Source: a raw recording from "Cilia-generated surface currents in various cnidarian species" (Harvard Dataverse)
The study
The authors applied concentrated fluorescent beads to live cnidarians of many groups and filmed them to trace any water movement along the body surface. There are usually three specimens or colonies per species, with no recorded treatments or controls.

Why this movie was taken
It is one raw recording of a broad survey, not chosen for what it shows. It is specimen #2 of Cassiopea andromeda, a scyphozoan, probably the small polyp stage (inferred). Beads are 1-5 µm; when they were added is not recorded. It is colour video under red fluorescence lighting. Beads are bright dots, clumps or clouds, and discs when out of focus; tints depend on lighting. Neither cilia nor tissue has a recorded label. Orientation is unknown; the round black border is the edge of the optics. The 300 frames, 0.0667 s apart, cover 22.0 to 42.0 s of a 135 s video, overlapping the part the authors tracked. One frame in 2 was kept, shrunk 2.25x and cropped. Scale is about 1.2 µm/pixel (inferred; whether before or after shrinking is not stated). Sinking, leftover flow, animal movement and mucus can also affect beads; camera or operator changes can shift the view, focus or brightness.

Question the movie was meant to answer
Do beads move along the animal's surface, and if so where, in which direction and how fast?

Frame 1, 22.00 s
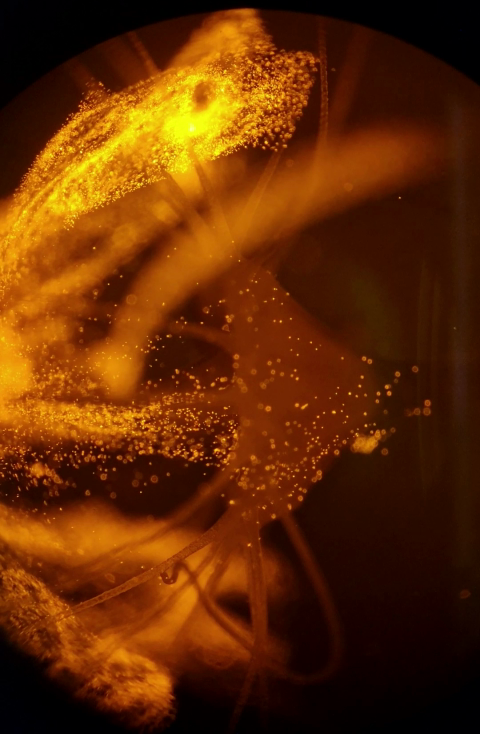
The animal is probably a Cassiopea scyphistoma, the sessile polyp of the upside-down jellyfish. Such a polyp has a stalk widening into a calyx, a ring of thin contractile tentacles around a mouth disc, and a central mouth on a raised hypostome, a plan described in related rhizostome polyps (PMC8445090). Many surface cells in scyphozoan polyps are thought to carry a cilium, and gland cells secrete mucus. In corals, beating cilia carry particles toward or away from the mouth for feeding and cleaning and stir the water at the surface (PMC7200650); tentacles capture prey with stinging cells and muscle bends or shortens the body.

Here the polyp presents a smooth, tapering body from whose broad end slender tentacles spread. The taper is more likely the calyx narrowing toward its stalk than the hypostome: no wider body continues behind the tentacles, and a few beads line up beyond the tip as if on a faint stalk. The mouth would then lie on the far side of the tentacle ring, where a dense band of beads begins. Beads also dot the cone and sit in a small clump near its tip. The heavily coated masses alongside could be mucus sheets, debris or other tissue.

The experiment asks whether cilia carry beads along this surface. The tentacles are extended, so the polyp looks relaxed rather than contracted. One frame cannot separate beads being transported from beads stuck in mucus, settling, or drifting in leftover flow.

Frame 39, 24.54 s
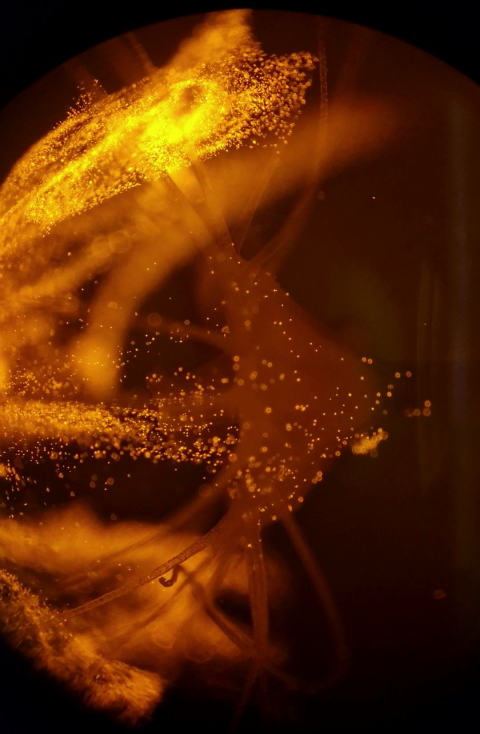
The polyp keeps its body still while water and particles stream over it toward the tentacle ring. Its surface carries two populations of beads. Most, including those just beyond the tip, hold almost the same positions and are probably caught in mucus. Others run as a narrow lane along one flank of the calyx, gaining speed from the tip toward the rim, slipping past the held beads and turning around the tentacle bases toward the bead band. The clump at the tip only changes shape slightly.

Two isolated beads well clear of the polyp, far apart from each other, travel the same way at roughly 13–30 µm/s, depending on how the scale applies; lane beads start near that speed and reach about 1.6 times it. Because the animal stays put, this is not a shift of the view. Behind the ring, beads swing inward from both margins and move away from the body in a band that is starting to thin. The coated masses and blurred strand drift the same way more slowly and unevenly, which favours loose mucus or debris over the polyp's own tissue.

At this size and speed viscosity dominates, so a passive body should slow the water beside it. Faster transport along the flank than far away therefore fits driving by surface cilia, although depth is unknown and no cilia are seen. The tentacles stay extended, with no contraction driving the motion.

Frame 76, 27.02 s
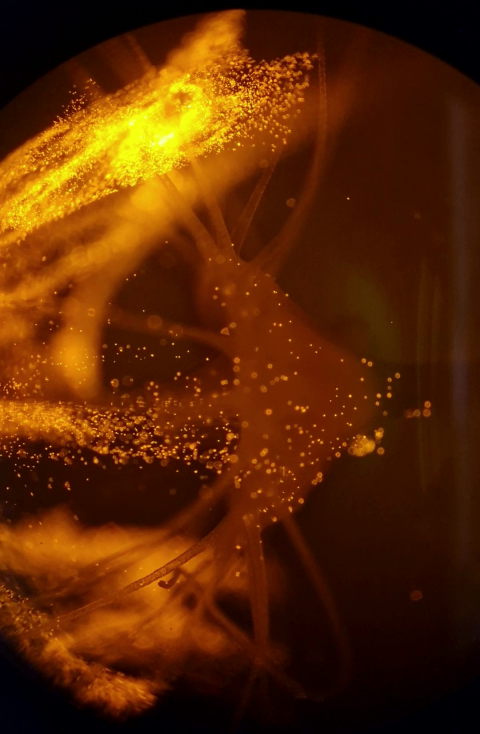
The polyp stays relaxed, with its cone and tentacles in place, while water keeps moving past it toward and beyond the tentacle ring. Isolated beads well clear of the body, including blurred ones at other depths, travel at about 14–32 µm/s, close to their earlier speed. The motion therefore reaches far from the skin, but it is not uniform: beads in the flank lane reach the rim at about 1.5 times the distant speed, and the band behind the mouth side moves about 1.4 times as fast. A stream that is quickest beside and behind the animal fits surface cilia dragging wider water along, although 2.5 s is too short to exclude slow decay or convection, and no cilia are seen.

A blunt lobe, probably the hypostome, shows through the band behind the ring. Some beads hold on it while others stream past.

Most beads on the cone remain fixed, which still suggests mucus capture. At the tip, the clump rounds up and shifts slightly toward the ring, leaving a few beads behind it, as a soft, loosely bound mucus mass would.

The coated mass beside the tentacles behaves similarly: its far tip hardly moves while its other end slides downstream. It is probably mucus snagged, perhaps on tentacles, and stretched by the flow. The blurred strand drifts off more freely, uncovering tentacles that have barely moved.

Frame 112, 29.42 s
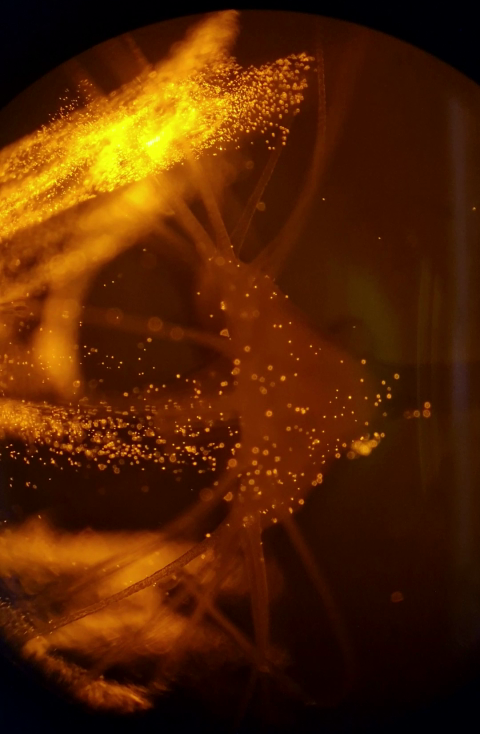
The polyp remains relaxed and still, while particles keep moving from its tip around the tentacle ring and away behind it. Isolated beads well clear of the body travel at about 13–38 µm/s, near their earlier speed. The blurred strand behind the ring moves the same way, so it is probably loose mucus carried passively by the water.

Successive beads follow almost the same lane along the calyx flank, faster than the distant ones, and enter the band near the tentacle bases. The body surface, or water close to it, is therefore supplying the band, as a ciliary conveyor would. The supply is only a few beads per second, fewer than the band carries off, so the band still thins.

A thin tentacle crossing the stream behind the ring holds its place, and two blurred beads along it stay put while free beads pass. They are probably stuck to its mucus or surface. Most other beads on the cone also hold still.

The snagged mass keeps shearing, with its far tip almost anchored, and the soft tip clump lengthens slightly. Steady speed alone does not prove cilia, because leftover flow or convection in a centimetre-wide dish can persist for tens of seconds; the extra speed near the body is the stronger evidence.

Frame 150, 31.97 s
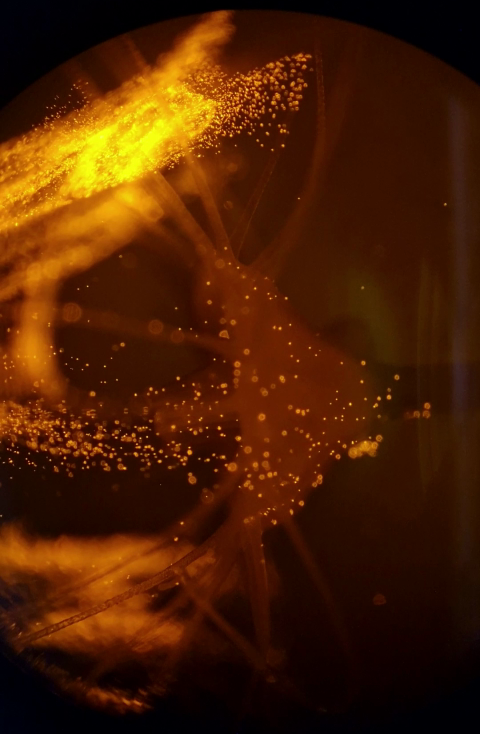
The polyp stays relaxed and still, with no contraction driving the flow, while beads continue along the flank of the calyx and leave its margin near the tentacle bases. Two depart from the region of one tentacle group and others from the opposite side, all turning inward toward the existing band behind the ring. The supply is steady but too small to stop the band thinning near the body.

Most distant beads keep their slow drift toward the ring, at about 13–30 µm/s; those in the flank lane move roughly 1.7 times as fast.

One small particle beside the cone behaves differently. It zigzags, briefly turns back against the drift, and passes in and out of focus while crossing the stream toward the tip's flank about twice as fast as distant beads. Neighbouring beads drift smoothly, so it is probably a swimming microbe rather than a tracer and does not show local inflow.

Most beads on the cone remain fixed, consistent with mucus capture, and the soft tip clump stretches slightly. The snagged mass keeps stretching from its held tip, probably as viscous mucus under drag.

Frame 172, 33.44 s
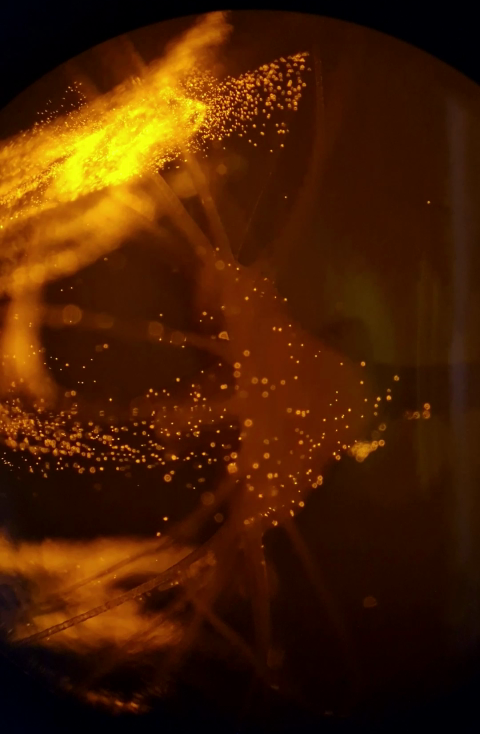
The polyp stays relaxed, its cone and extended tentacles steady, while its surface both holds and passes particles. Most beads on the cone and tip hold position, probably in mucus, yet others slip along the flank and over the tentacle-side half of the cone, including one bright bead, up to about 20–50 µm/s depending on scale. The fastest exceed isolated beads well clear of the body by up to about 1.7 times. Beads drifting passively close to a body should lag behind open water, so this lane is probably driven by surface cilia, although it could run in the water just in front of the cone.

The erratic particle beside the tip continues steeply toward the flank, still faster than distant beads, then blurs as it leaves focus. Its jerky path remains that of a probable swimmer, so it says little about the water.

Two beads near one tentacle group keep drifting away behind the ring, while the band there thins further. The snagged mass still shears from its held tip, and the tip clump loosens slightly, as soft mucus would under drag.

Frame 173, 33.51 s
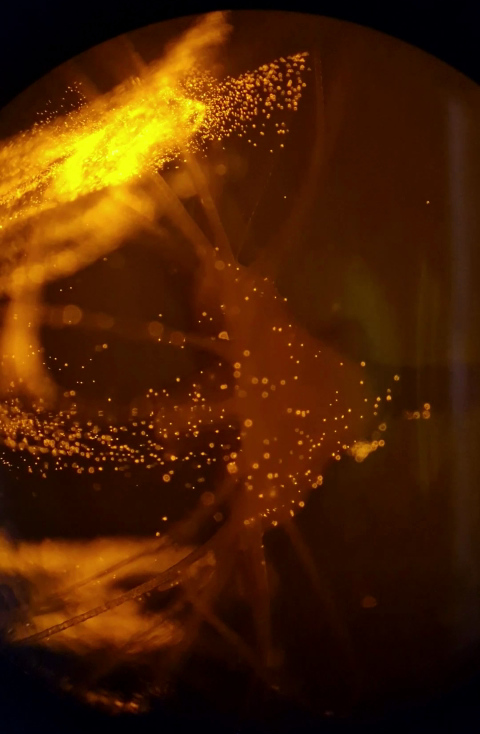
The polyp does not visibly change over this fifteenth of a second: the cone, extended tentacles, tip clump and snagged mass all keep their places. There is therefore no twitch or contraction, and muscle is not pushing the water at this moment.

Free beads simply continue the stream. Taken together, the many beads in the band behind the ring advance by what corresponds to about 19–42 µm/s, and the few still moving along the calyx flank also step toward the ring. Beads held on the cone and the blurred ones along a tentacle show no net displacement. That difference fits particles held by mucus or tissue while water passes, but a single bead's step over so short a time is too small to give its own speed.

Cilia often beat around ten times per second in other animals, so this interval may span only about one beat, too short to tell ciliary driving from leftover flow.

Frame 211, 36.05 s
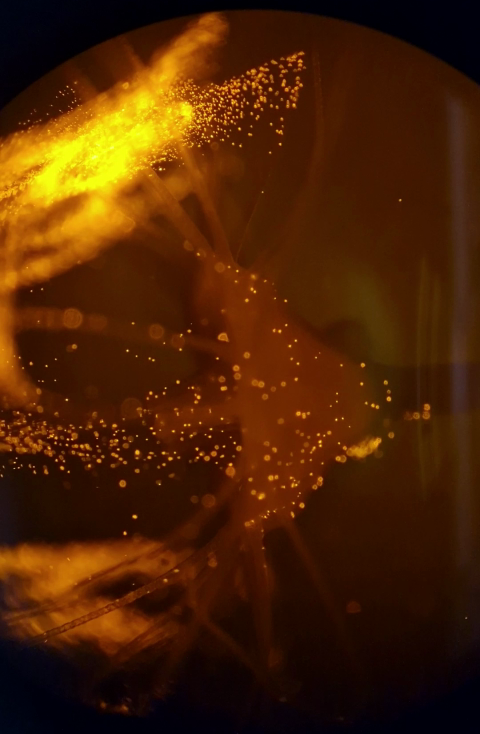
The polyp stays relaxed while water streams past it and gradually clears loose beads from behind its tentacle ring. Distant beads on either side, including one newly arrived, still travel in the same direction at about 14–30 µm/s; a blurred one is slower. Several veer slightly outward, as water does around an obstacle.

Closer in, the flow is faster. Beads along the calyx flank reach about 1.7 times the distant speed, and the band behind the mouth side moves about 1.4 times as fast, with beads beside it swinging inward to join. Viscous water passing an inert body should be slowed near it, so the pattern favours pumping by surface cilia, although dish circulation or squeezing between mucus and tentacles cannot be excluded.

Free beads behind the ring cross a tentacle on which two blurred beads remain fixed, so the tentacle or its mucus probably holds them. A bead slips away from the base of one tentacle group, renewing the supply to the thinning band.

Most cone beads stay fixed. The snagged mass keeps shearing, its body sliding at about three-quarters of the distant speed while its tip hardly moves, as tethered mucus would.

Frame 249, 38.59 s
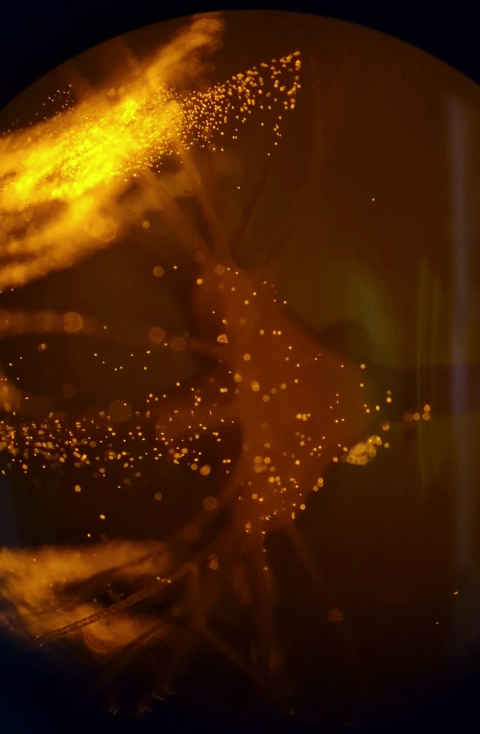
The polyp stays relaxed with its tentacles out, and water continues past it without muscle contraction. One tentacle in the group on one side comes to show a sharp bend, probably by slow bending or slackening, but the body does not shorten. Free beads well clear of the body move about 14–32 µm/s toward the ring and again veer slightly outward. Behind the tentacle ring the whole band, not just single beads, moves about 1.3–1.4 times faster, and beads in the flank lane are faster still. A passive wake behind an obstacle would usually be slower, so local ciliary driving is more plausible here, although differences in depth or eddies could contribute.

A blurred bead near one tentacle group moves away from the rim and inward toward the body axis, and small beads behind the calyx also converge. The water thus appears to part around the cone and close behind it, passing the blunt hypostome.

Most cone beads and a blurred bead on a tentacle remain held. The tip clump changes from a compact streak to a rounder group of discs, probably soft mucus loosening or tumbling out of focus. The snagged mass keeps shearing from its tethered tip, while the loose strand has nearly washed away.

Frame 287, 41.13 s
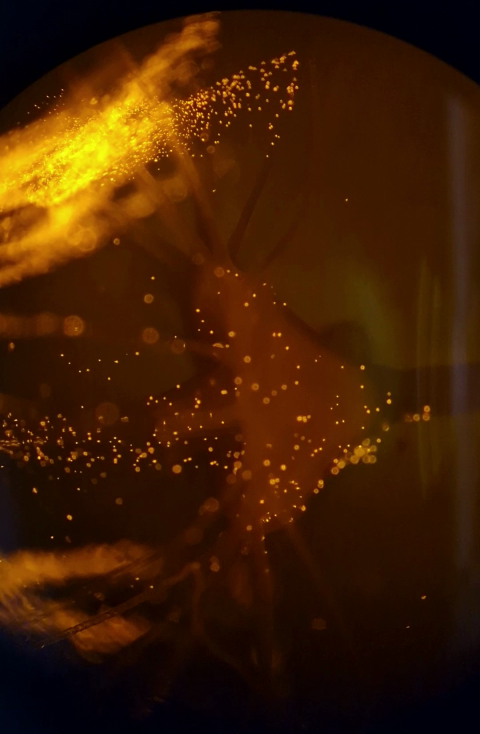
The polyp stays relaxed while water keeps streaming past it, without muscle contraction driving it. Beads well clear of the body travel about 13–34 µm/s, depending on how the scale applies; there is still no sign of the flow dying away.

Behind the tentacle ring, the axial band moves about 1.4 times as fast as distant beads, and several beads in the open gap between the band and the loose mass are about 20–60% faster. Cilia could add this speed, but water squeezed between tentacles and mucus could also accelerate. Beads near the opposite tentacle group swing inward toward the body axis, supporting closure of the flow behind the calyx. Fewer beads now run along the calyx flank, so the band is less supplied and continues to thin.

The tip clump spreads into a row of beads along the cone's flank toward the ring. Its leading beads creep at first and then speed up as they come free, probably as mucus yields to drag or is carried by surface cilia. Most cone beads stay held, but a particle long fixed on the rim beside a tentacle begins to creep along it. One blurred bead along the tentacle slips slightly while its neighbours hardly move, so adhesion there is uneven. The snagged mass continues to shear from its tethered tip.

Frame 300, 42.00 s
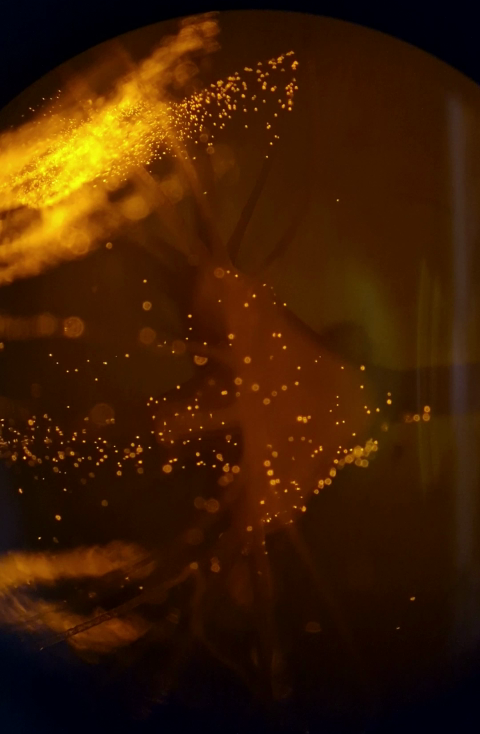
The polyp ends this stretch relaxed and still, while water keeps passing from its tip toward and beyond its tentacle ring. Distant beads travel about 13–34 µm/s, depending on how the scale applies, within the earlier range, so the flow has shown no clear fading over 20 s. Sustained pumping by cilia fits this and the faster flow near the body; slow circulation or convection in the dish could still contribute.

A large blurred particle that had been held on the rim beside a tentacle breaks free and moves away from the body and inward toward the axis, roughly 1.6 times faster than distant beads. The mucus there probably gave way. Others near the tentacle group at that margin also swing inward, again showing flow closing behind the calyx. Surface cilia may speed it up, or water may be squeezed between tentacles.

At the tip, the former clump is stretching into a line of beads along the flank toward the ring. Its leading beads now move slightly faster than distant water, probably as soft mucus carried by flow or cilia. Most other cone beads stay held. The polyp therefore both traps particles and sheds some, but no beating cilia are resolved.

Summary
The polyp stayed relaxed from 22.0 to 42.0 s, with tentacles out and no contraction, while water streamed from its tip past its tentacle ring. Distant beads kept nearly constant speed, about 13–34 µm/s depending on scale. Closer in, a lane of beads ran along one flank of the body from the first seconds, speeding up toward the rim to about 1.6 times the distant speed. Beads from both margins turned inward behind the ring and joined an axial band moving about 1.4 times as fast as distant water. Many other body beads stayed put, probably in mucus. The band thinned to less than half its beads as supply dwindled. One coated mass sheared from a nearly fixed tip, and a loose strand washed away. From 38.59 to 42.00 s the tip clump spread into a row along the flank, and a particle held on the rim broke free at about 41 s. One erratic particle beside the cone (about 27–34 s) was probably a swimming microbe, not a tracer.

The cone is most likely the calyx narrowing toward the stalk. No body continues behind the tentacles, beads beyond the tip stay fixed as if on a faint stalk, and a blunt lobe, probably the hypostome, shows behind the ring by 27.02 s. Flow then runs aboral to oral.

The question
Largely answered for direction and speed, not for cause. Beads move along the calyx from tip to tentacle ring, around the rim, and away behind the mouth side: about 15–30 µm/s near the tip, 20–50 µm/s near the rim, 19–43 µm/s in the band, and 13–34 µm/s in open water, the ranges mainly reflecting uncertain scale. Behind the ring, speed is greatest near the body axis and falls by about 40% toward the sides. Comparing 22.00, 24.54, 29.42, 33.44 and 38.59 s shows this best. Many surface beads hardly move. An inert body should slow viscous water near it, so faster flow beside and behind the polyp, steady over 20 s, makes surface cilia the likely driver. Convection, dish circulation and bead depth remain uncertain, and no cilia are resolved.

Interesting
1. Lane beads speed up along the flank, and the clump's leading beads creep at first, then slightly outrun distant water by 42.00 s. Passive flow should slow at skin, so cilia probably carry particles and loosened mucus. The speed difference is clear; the cause is moderately certain, since depth is unknown. High-speed imaging of cilia, and bead tracking before and after reversibly stopping them, would test this.

2. Some beads stay held on body and tentacle while others slip past or leave, as the rim particle did. Sticky mucus may be patchy, separating capture from cleaning. Uneven holding is clear; mucus as its cause is probable. Lectin staining with bead tracking, with and without a mucolytic, could test it.

3. Water converges from both margins behind the tentacle ring into a stream past the hypostome, which could bring particles near the mouth or carry waste away. The convergence is clear; a feeding or cleaning role is a guess. Compare live, cilia-arrested and model polyps in still and imposed flow, tracking in three dimensions and scoring food capture.

